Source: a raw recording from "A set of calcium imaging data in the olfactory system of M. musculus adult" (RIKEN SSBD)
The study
In vivo two-photon GCaMP imaging at several levels of the adult mouse olfactory system (sensory neurons, their axon terminals in glomeruli, mitral/tufted cells), comparing activity during nasal airflow and during odors at several dilutions.

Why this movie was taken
It is one of a series of odor recordings, here hexylaldehyde 1:100 (dilution inferred from the file name), in a living tracheotomized mouse with artificial sniffing, one cycle per 0.6 s (inferred). GCaMP3 reports calcium in mitral/tufted cells, probably dendrites in glomeruli (inferred). Both panels show the same 509 x 509 µm field. Left: fluorescence, gray. Right: dF/F against the mean of 48-53 s; black no change, red to yellow to white increase, blue to cyan decrease. There are 88 frames, 0.429 s apart, from 39.9 to 77.3 s of an 81 s recording. Stimulus times are not recorded; odor onset near 55 s is inferred, offset unknown. Frames are a 3-frame running mean, spatially smoothed, without motion or bleaching correction. Single sniffs cannot be resolved; fast flicker or banding may be aliasing.

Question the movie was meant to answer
Does mitral/tufted cell calcium change around the odor period, and if so where, when and in which direction?

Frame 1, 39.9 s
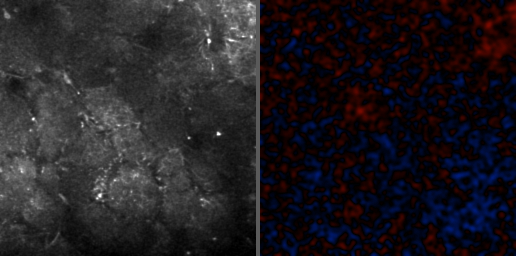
Mitral and tufted cells, the output neurons of the olfactory bulb, are at rest here or following the sniff rhythm, about 15 s before the inferred odor onset. Each typically sends one apical dendrite into a glomerulus, where axons of sensory neurons sharing one odorant receptor release glutamate onto its tuft. The resulting depolarization opens calcium channels, which GCaMP3 reports, while periglomerular and granule cells can inhibit the same neurons. Rounded patches of fine neuropil with darker gaps between them are probably glomeruli packed with these tufts; the bright puncta and short strands along their edges are probably dendrites or small cell bodies.

Because the mouse is tracheotomized, airflow through the nose is set separately from breathing. In other work, airflow alone can drive sensory neurons, so odor is added to a bulb that may already be active. Hexylaldehyde should excite some glomeruli and perhaps suppress others.

For now calcium is close to the later reference level, with mostly fine-grained noise. One central glomerulus and the bright neuropil at one corner sit slightly above it, and a broad area of dim tissue slightly below. These weak offsets could be ongoing activity, but slow tissue drift or bleaching could also produce them.

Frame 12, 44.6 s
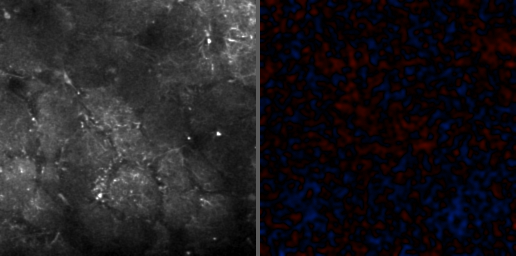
The mitral and tufted cells hold a steady baseline, with no lasting calcium rise or fall in any glomerulus, as expected some 10 s before the inferred odor onset. The weak offsets noted earlier fade within about a second. By 44.6 s the dim tissue is slightly low again, and a dimmer glomerulus next to the bright corner neuropil is slightly high. Bleaching alone would give a one-way decline, and the whole field stays within about 0.5% of reference, so it explains these swings poorly. Waxing and waning airflow-driven or spontaneous input, sniff aliasing, or small tissue movements fit better.

The most distinct signal is a compact rise at the edge of a small glomerulus beside the large beaded one. It builds over about a second to roughly 9% at 43.8 s, spreads weakly into the neuropil, and has halved by 44.6 s. It stands clearly above the noise and landmarks do not shift, so a short burst in a few dendrites or tufts is the likelier reading. It is far too small and local to count as a field-wide response, and shows the size of spontaneous events that an odor signal must exceed.

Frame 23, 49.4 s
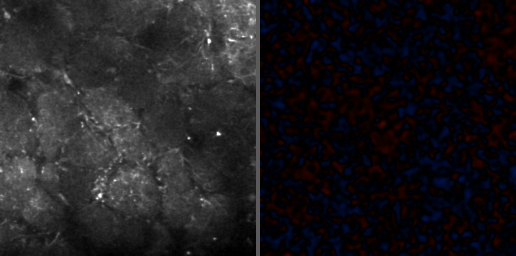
Mitral and tufted cells remain at baseline, with no glomerulus holding a calcium change as the inferred odor onset approaches. The dim tissue at one corner, slightly low at 44.6 s, is slightly high by 46.8 s and near reference again by 48.5 s. This back-and-forth again argues against simple bleaching and fits fluctuating input, sniff aliasing or small tissue movements. In such dim tissue, a few photons more or less also change dF/F noticeably.

The most glomerulus-like signal is a faint, compact rise at 47.6 s within the small glomerulus flanking the large beaded one, mostly gone by 48.5 s. Tufts sharing that glomerulus may have received a brief common input, since they draw on the same sensory axons, but one weak transient cannot establish this.

The calmer map at 48.5 and 49.4 s does not show that the cells quieted, because these frames belong to the reference period and should lie near zero.

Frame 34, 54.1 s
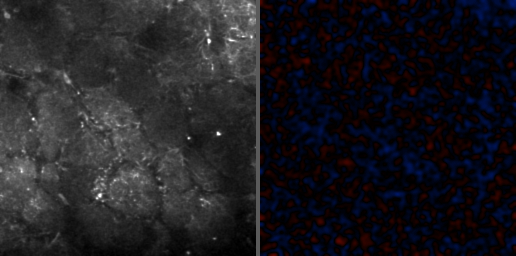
Mitral and tufted cells are still at baseline just before the inferred odor onset, and no glomerulus holds a calcium change. The clearest fluctuation is in the central glomeruli: part of this neuropil is faintly high at 49.4 s, a neighbouring patch is low at 50.2 s, and the area is weakly high again at 52.4 s. The bright corner neuropil and the tissue beside it are also low at 50.2 s and high around 52 s. Distant glomeruli rising and falling together would fit a shared input such as airflow, aliased by slow sampling, but small movements of the whole tissue could look the same.

By 54.1 s, weakly low patches cross the central glomeruli, the dimmer tissue beside them and the corner neuropil. Mild inhibition or a lull in input is possible, but the dips are no larger than the earlier swings and follow no single glomerulus, so they are not evidence of odor-evoked suppression.

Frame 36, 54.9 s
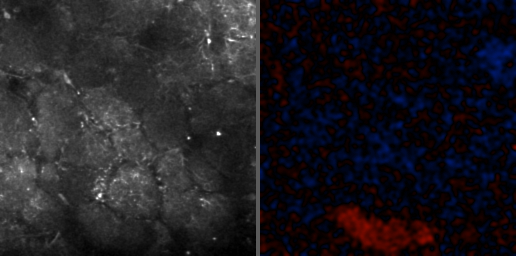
Mitral and tufted cells feeding one glomerular region have begun the first clear calcium rise of the recording, close to the inferred odor onset. The dim neuropil just beneath the large beaded glomerulus is near baseline at 54.5 s and about 11% up across a broad, continuous band by 54.9 s. The beaded glomerulus itself does not join in, and surrounding landmarks stay in place, so tissue movement is an unlikely cause. Probably sensory axons carrying a hexylaldehyde-sensitive receptor are releasing glutamate onto many tufts at once. The band could cover one glomerulus or two adjoining ones. It may look first only because its lines are scanned last in each 0.4 s frame: in two repeat trials it rises together with other glomeruli.

The dimmer glomerulus beside the bright corner neuropil is low at the same time, more compactly than before, while the bright neuropil is at baseline. Odor-evoked suppression is possible, but the dip was already building before the rise and remains weak. The central glomeruli keep a slight dip, so neither is yet convincing suppression.

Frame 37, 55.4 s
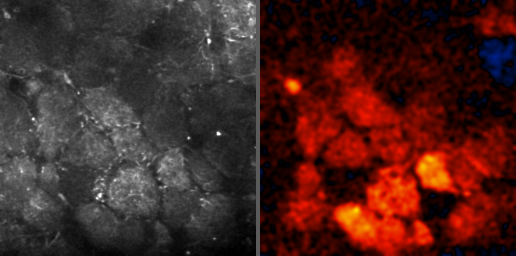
Mitral and tufted cells across many glomeruli are now excited, less than half a second after the first region responded. Hexylaldehyde at this fairly high concentration probably drives many receptor types. The rise is about 50% in the early band, in a glomerulus flanking the large beaded one, and in a compact body below the upper left glomerulus, probably a tufted cell body or small dendritic tuft. The beaded glomerulus has joined more moderately, with small quiet holes that may be cell bodies or vessels among the tufts. The central glomeruli rise weakly, so their earlier dip was not suppression.

Glomeruli on either side of the beaded one stay near baseline with sharp borders, as expected if each receives its own receptor input. Out-of-focus light may add to the weaker, diffuse rises. The early band now resolves into at least two, perhaps three, compartments. Its neighbour has already caught up, so line-by-line scanning could account for the band's lead without higher receptor sensitivity.

The dimmer corner glomerulus stays low, now more distinctly, while the bright neuropil just beside it rises. Local inhibition or reduced sensory input could each do this.

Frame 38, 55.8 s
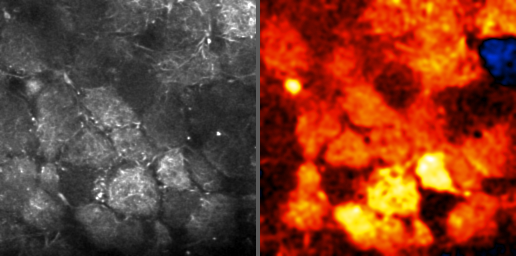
Mitral and tufted cells in a second, large group of glomeruli are now excited. Neuropil across the upper field, near baseline at 55.4 s, rises strongly by 55.8 s, and thin strands, probably dendrites, brighten in place. The lag of about one frame need not mean less sensitive receptors or an extra sniff: if these lines are scanned early in each frame, a rise starting mid-frame would reach them one frame late. The early glomeruli climb further, and the beaded one nearly catches up; frame averaging stretches these rises.

At least four patches stay near baseline: the two beside the beaded glomerulus, a rounded one in the middle and a dim one to its right. Their sharp borders beside active tissue fit receptor-specific input, perhaps offset by inhibition.

The dimmer glomerulus beside the bright corner neuropil still loses calcium against rising neighbours, making odor-evoked suppression likely, through local inhibition or reduced sensory input. The bright neuropil itself is strongly excited.

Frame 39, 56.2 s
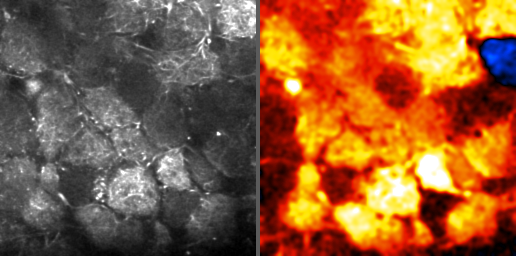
Mitral and tufted cells are intensifying an established response rather than recruiting many new glomeruli. Calcium climbs in nearly every region already active at 55.8 s, probably because input from successive sniffs adds up and GCaMP3 decays slowly; frame averaging also smooths the climb.

The gains are uneven. Upper-field glomeruli rise steeply, and the one near the upper left corner doubles to about 80%, overtaking a central glomerulus that led it at 55.8 s but now gains little, near 60%. The right part of the early band also nearly levels off. Different receptor sensitivities, adaptation, or inhibition limiting some glomeruli could explain this. The bright neighbour reaches the top of the display scale, so its true peak is hidden. The compact body below the upper left glomerulus is also near that limit.

The quiet patches, including another along the left edge, remain low beside active neighbours, so out-of-focus light contributes little there. The suppressed corner glomerulus deepens from about -13% to -19% as excitation grows, consistent with growing inhibition or a progressive loss of sensory drive.

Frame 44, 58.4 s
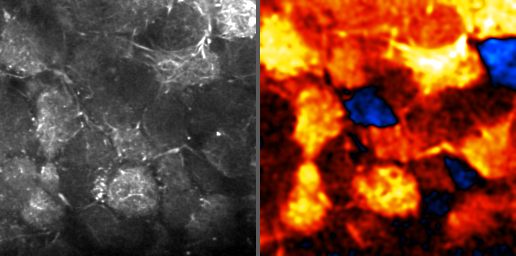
Mitral and tufted cells in different glomeruli now follow separate time courses. The band beneath the beaded glomerulus and its bright neighbour fall nearly to baseline by 58.4 s. The compact body below the upper left glomerulus and parts of the upper field lose well over half their signal too, so fast decline is not special to one region. The beaded glomerulus drops by about 40%, while the upper left, left-hand, strand-rich and bright corner glomeruli stay high. Some upper neuropil still climbs until about 57.1 s as the band falls, so odor removal is unlikely to explain the first losses. Sensory neuron adaptation, reduced transmitter release or recruited inhibition could end these responses selectively.

The central glomerulus that stopped gaining reverses fully, reaching baseline at 57.5 s and about -10% by 58.4 s. A narrow glomerulus beside the bright neighbour does the same more weakly. This undershoot needs more than lost odor excitation: probably delayed inhibition, or loss of ongoing airflow-driven input. The suppressed corner glomerulus deepens slightly.

A strand bordering the fading neighbour stays elevated, so it is probably a dendrite serving another glomerulus.

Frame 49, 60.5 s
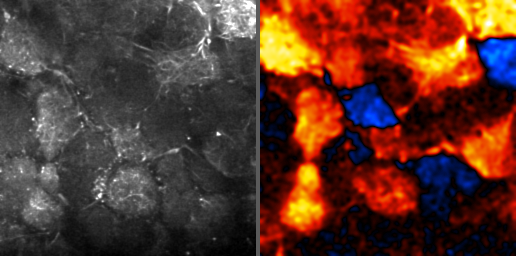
Mitral and tufted cells in one of the strongest early-responding glomeruli now swing from excitation to suppression. The beaded glomerulus's bright neighbour, still slightly raised at 58.4 s, reaches baseline by 59.2 s, then goes below it until about 60.1 s and levels off, joining the narrow low glomerulus beside it. Slow GCaMP3 decay would only return it to baseline, so delayed inhibition, or loss of airflow-driven input as sensory neurons adapt, is more likely. In other work, suppressed mitral/tufted calcium was nearly always matched by reduced glutamate input (PMC8059884), which favors lost drive. The early band below settles near baseline with only speckled dips.

The beaded glomerulus steadily loses more than half of its remaining calcium, and the strand-rich upper glomerulus declines more modestly. The upper left, left-hand and bright corner glomeruli remain high, suggesting continued excitation. The central glomerulus keeps sinking, to about -16%, while the corner one holds its low level.

The strand stays raised along the newly suppressed border and runs toward the still-active glomerulus on the right, supporting its reading as that glomerulus's dendrite.

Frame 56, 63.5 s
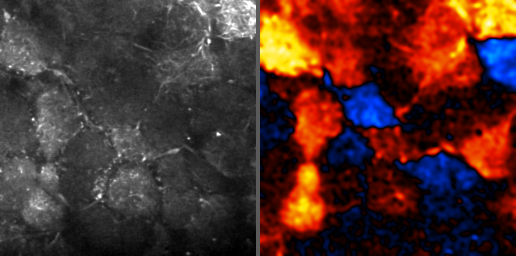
Mitral and tufted cells are losing most of the early excitation, while some glomeruli stay active and suppression spreads to another. The beaded glomerulus fades from moderate calcium at 60.5 s to near baseline by 63.5 s, leaving one small raised spot, probably a dendrite or cell body still active or slower to clear calcium. Its gradual fall, without undershoot so far, fits waning input plus slow GCaMP3 decay.

The patch above and to its left, only partly low at 60.5 s, becomes a continuous, glomerulus-shaped area below baseline. This fits delayed inhibition or lost airflow-driven drive better than uniform bleaching, although bleaching could add to the weak, speckled dips in the dim lower tissue.

In the upper field, the strand-rich glomerulus declines as the rounded one above it rises modestly. Such opposite changes need separate inputs or release from inhibition, and do not settle whether odor remains. The upper left and bright corner glomeruli stay high, and the established suppressed glomeruli stay low.

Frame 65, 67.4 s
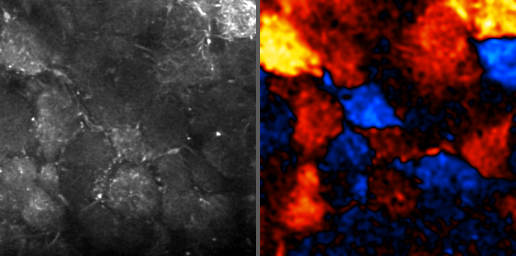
Mitral and tufted cells are losing excitation glomerulus by glomerulus, while inhibition or reduced sensory drive still holds the suppressed ones down. The left-hand glomeruli and the one on the right hold a plateau until about 66.1 s, then drop more clearly by 67.4 s, with dim tissue elsewhere also slipping lower. This late, shared step is too quick for bleaching. The two repeat trials show the same step at nearly the same time, about 12 s after the first rise, so a chance lull or focus shift is unlikely. Waning odor input near 67 s is the best reading, though no stimulus record confirms it.

The upper left and bright corner glomeruli stay high, so their input, or slow calcium clearance, outlasts that of the others. The strand-rich glomerulus keeps fading relative to the rounded one above it.

Suppression becomes clearer in a narrow strip of punctate neuropil flanking the beaded glomerulus from 64.8 s, and the patch above it deepens by 67.4 s. The beaded glomerulus itself remains near baseline, with its raised spot weakening. Low signals beside it therefore probably reflect separate inputs or local inhibition.

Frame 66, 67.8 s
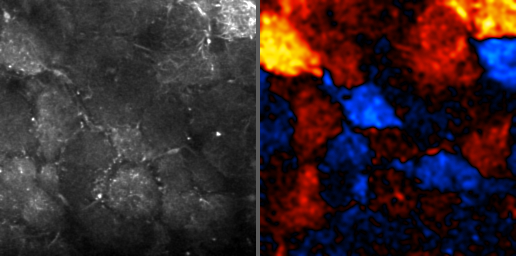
Mitral and tufted cells of the left-hand glomeruli keep losing excitation. The lower left pair, still clearly active at 67.4 s, drops most, from about 42% to 20%, the glomerulus above it dims less, and the one on the right also falls. Because frames are averaged over three, this is probably one continuing step rather than a new event. Dim tissue does not sink with them, and a patch right of the beaded glomerulus even edges above baseline, so a focus shift or bleaching across the whole field is less likely. Weakening sensory input, followed by calcium clearance, fits better.

The upper left and bright corner glomeruli begin to slip, by about a tenth to a seventh, but remain high, so they join the decline later or more slowly. The strongly suppressed glomeruli stay low as neighbours fade. Their inhibition therefore probably does not track those neighbours' activity moment to moment, or their own airflow-driven input remains reduced. The raised spot in the beaded glomerulus persists, but at its weakened level.

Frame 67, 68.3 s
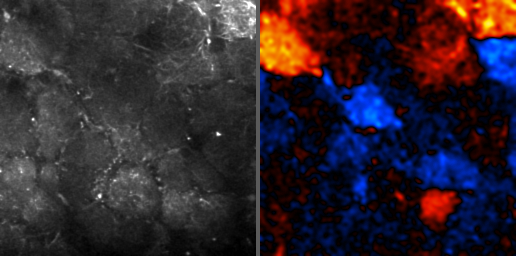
Mitral and tufted cells in one glomerulus switch on as many others fall silent. The glomerulus to the right of the beaded one, the patch that stayed quiet through the early response, was barely above baseline at 67.8 s and is now strongly raised, near 30%, compact and sharply bordered. Its tufts probably share a sudden excitatory input: an off-response as odor ends, release from inhibition, or a late burst of sensory drive. Tissue movement would hardly raise just one glomerulus. The two repeat trials show the same switch within 0.1 s, so it is locked to the stimulus.

The left-hand glomeruli, the small one above the beaded glomerulus and the one on the right drop to near baseline. This coordinated loss makes odor removal likely, though still unconfirmed. The strand bordering the suppressed neighbour fades too, but because so many glomeruli fall together this says little about which one it serves.

The upper left and bright corner glomeruli are still raised but now fall clearly, each by about a fifth to a quarter. The central and corner suppressed glomeruli have not recovered, so their suppression outlasts much of the surrounding excitation.

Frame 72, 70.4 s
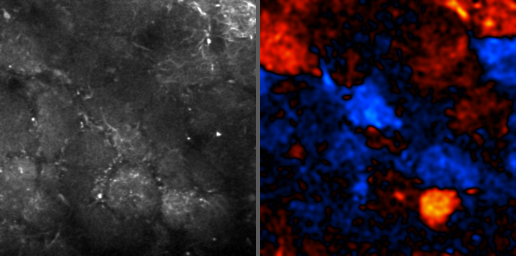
Mitral and tufted cells in the late-responding glomerulus right of the beaded one strengthen their response and then hold it. Calcium climbs until about 69.1 s and stays near 55-60% through 70.4 s. Since GCaMP3 would visibly decay over this time after one brief burst, its tufts are probably still being driven, by a prolonged off-response, release from inhibition or renewed sensory input. The suppressed neighbour across its border stays low, so any release from inhibition is local.

A second, weaker late rise builds in the dim glomerulus below the suppressed corner one, gathering from scattered specks into a rounded patch between 69.1 and 70.4 s. Its gradual growth within one territory suggests shared input, though dim tissue makes its size uncertain.

The persistent responses now collapse as well. The upper left glomerulus roughly halves between 68.3 and 70.4 s, most of it by 69.1 s, and the bright corner glomerulus loses more than half. The corner suppressed glomerulus begins a slow recovery, from about -25% to -19%, while the central one does not recover. Suppression can thus outlast most excitation, with a different duration in each glomerulus.

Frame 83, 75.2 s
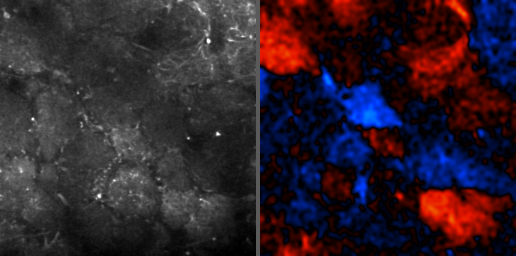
Mitral and tufted cells of the bright corner glomerulus now swing from sustained excitation to suppression. Their calcium falls to near baseline by 72.6 s and below it by 74.3 s, as the dense neuropil dims and leaves individual strands more visible. Slow GCaMP3 decay alone would stop at baseline, so delayed inhibition or reduced airflow-driven input is more likely. The thick strand alongside stays raised, so it probably serves another glomerulus, and a focus shift is unlikely.

The suppressed glomerulus beside it continues to recover, to about -8%. Release from the corner glomerulus's lateral inhibition is possible, but its own input could also be returning. The central suppressed glomerulus does not recover.

The late responder right of the beaded glomerulus declines from about 72 s, while its adjoining neighbour rises from near baseline to about 20%. The strand-rich glomerulus strengthens slightly, and weak patches appear left of the beaded glomerulus and above it. These staggered rises suggest off-responses or rebounds with separate timing. The upper left glomerulus stays modestly raised, at about a third of its odor-period level.

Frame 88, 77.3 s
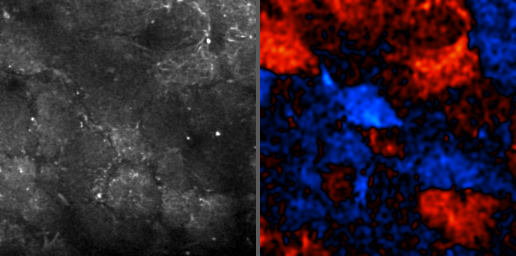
Mitral and tufted cells mostly hold the late pattern, so the bulb has not returned to its reference state about 22 s after the inferred odor onset. Activity in the strand-rich glomerulus sags slightly until about 76.4 s, then climbs above its 75.2 s level by 77.3 s, most along its curved, dendrite-rich margin. Its tufts may be receiving renewed sensory drive or losing inhibition, but the gain is modest and the movie ends before showing whether it lasts.

The dim glomerulus below it slowly loses its weak late rise, so the two probably have separate inputs. The upper left glomerulus and the late-active pair right of the beaded one stay raised, while the bright corner and central glomeruli stay suppressed. Such lasting, opposite states argue against simple bleaching and fit continuing differences in sensory drive and local inhibition. Without a recorded odor offset, late rises cannot be firmly called off-responses.

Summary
Mitral and tufted cells receive glutamate from sensory axons in glomeruli, each served by one receptor type, while interneurons can inhibit them. GCaMP3 reports the resulting calcium, probably in their dendrites.

From 39.9 to 54.5 s they held a fluctuating baseline. At 54.9 s the region beneath the beaded glomerulus rose. Many others followed at 55.4 s and the upper field at 55.8 s, an order that line-by-line scanning could largely produce, while a corner glomerulus fell below baseline. Excitation grew through 56.2 s, then time courses diverged. The early band and its bright neighbour had nearly returned to baseline by 58.4 s, when the central glomerulus had swung from excitation to suppression. The neighbour undershot after 59.2 s, whereas left-hand glomeruli stayed active until about 67 s. At 68.3 s a previously quiet glomerulus switched on as others faded, and by 70.4 s the longest-lasting responses had fallen steeply too. The bright corner glomerulus became suppressed by 74.3 s. At 77.3 s raised and suppressed glomeruli still coexisted, so the bulb had not returned to its reference state. Adaptation, delayed inhibition and altered airflow-driven input could all contribute.

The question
Yes: calcium changes strongly around the inferred odor onset, in both directions and glomerulus by glomerulus. The movie answers where, when and in which direction clearly, but why only partly. The baseline at 39.9 s and first rise at 54.9 s set the timing, to within about a frame because of averaging and scanning. At 58.4 s broad excitation surrounds sharply bounded suppressed glomeruli, and at 67.8 and 77.3 s suppression persists as excitation wanes or moves. Sharp borders, opposite neighbouring changes and stable landmarks argue against movement or bleaching. Two repeat trials of the same field show nearly the same map, the same central and corner suppression, and the same fall about 12 s after the rise, so these changes are locked to the stimulus. Without recorded stimulus times or an air-only control, the fall near 67 s is only probably odor offset, and hexylaldehyde cannot be separated from any accompanying change in airflow.

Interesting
1. The early band and its bright neighbour lose excitation within about 3 s, while left-hand and upper left glomeruli hold theirs for about 12 s. The most sensitive sensory neurons may adapt or enter depolarization block at high concentration, or recruit inhibition; in other work, glutamate input to many glomeruli became strongly adapting at higher concentration (PMC8059884). The early loss is clear, whether these glomeruli truly respond first is not, and the cause is uncertain. A dilution series with imaging of sensory axon terminals would test it: weaker odor should prolong these responses if adaptation is responsible.

2. The central glomerulus switches from excitation to suppression that lasts about 20 s, to the movie's end. This could be prolonged inhibition or lost airflow-driven input. In other work, suppressed mitral/tufted calcium was nearly always matched by reduced glutamate input (PMC8059884), which leans toward lost drive. I am confident of the reversal, which both repeats share, less so of the mechanism. Stopping airflow, blocking GABA receptors locally and imaging axon terminals would separate these.

3. The glomerulus right of the beaded one, quiet early, switches on at 68.3 s as left-hand glomeruli fade, and does so at the same time in both repeats. This could be an off-response, release from inhibition or late sensory drive. The timing is clear and the link to offset now likely, though not proven. Varying odor duration would show whether the rise follows offset.

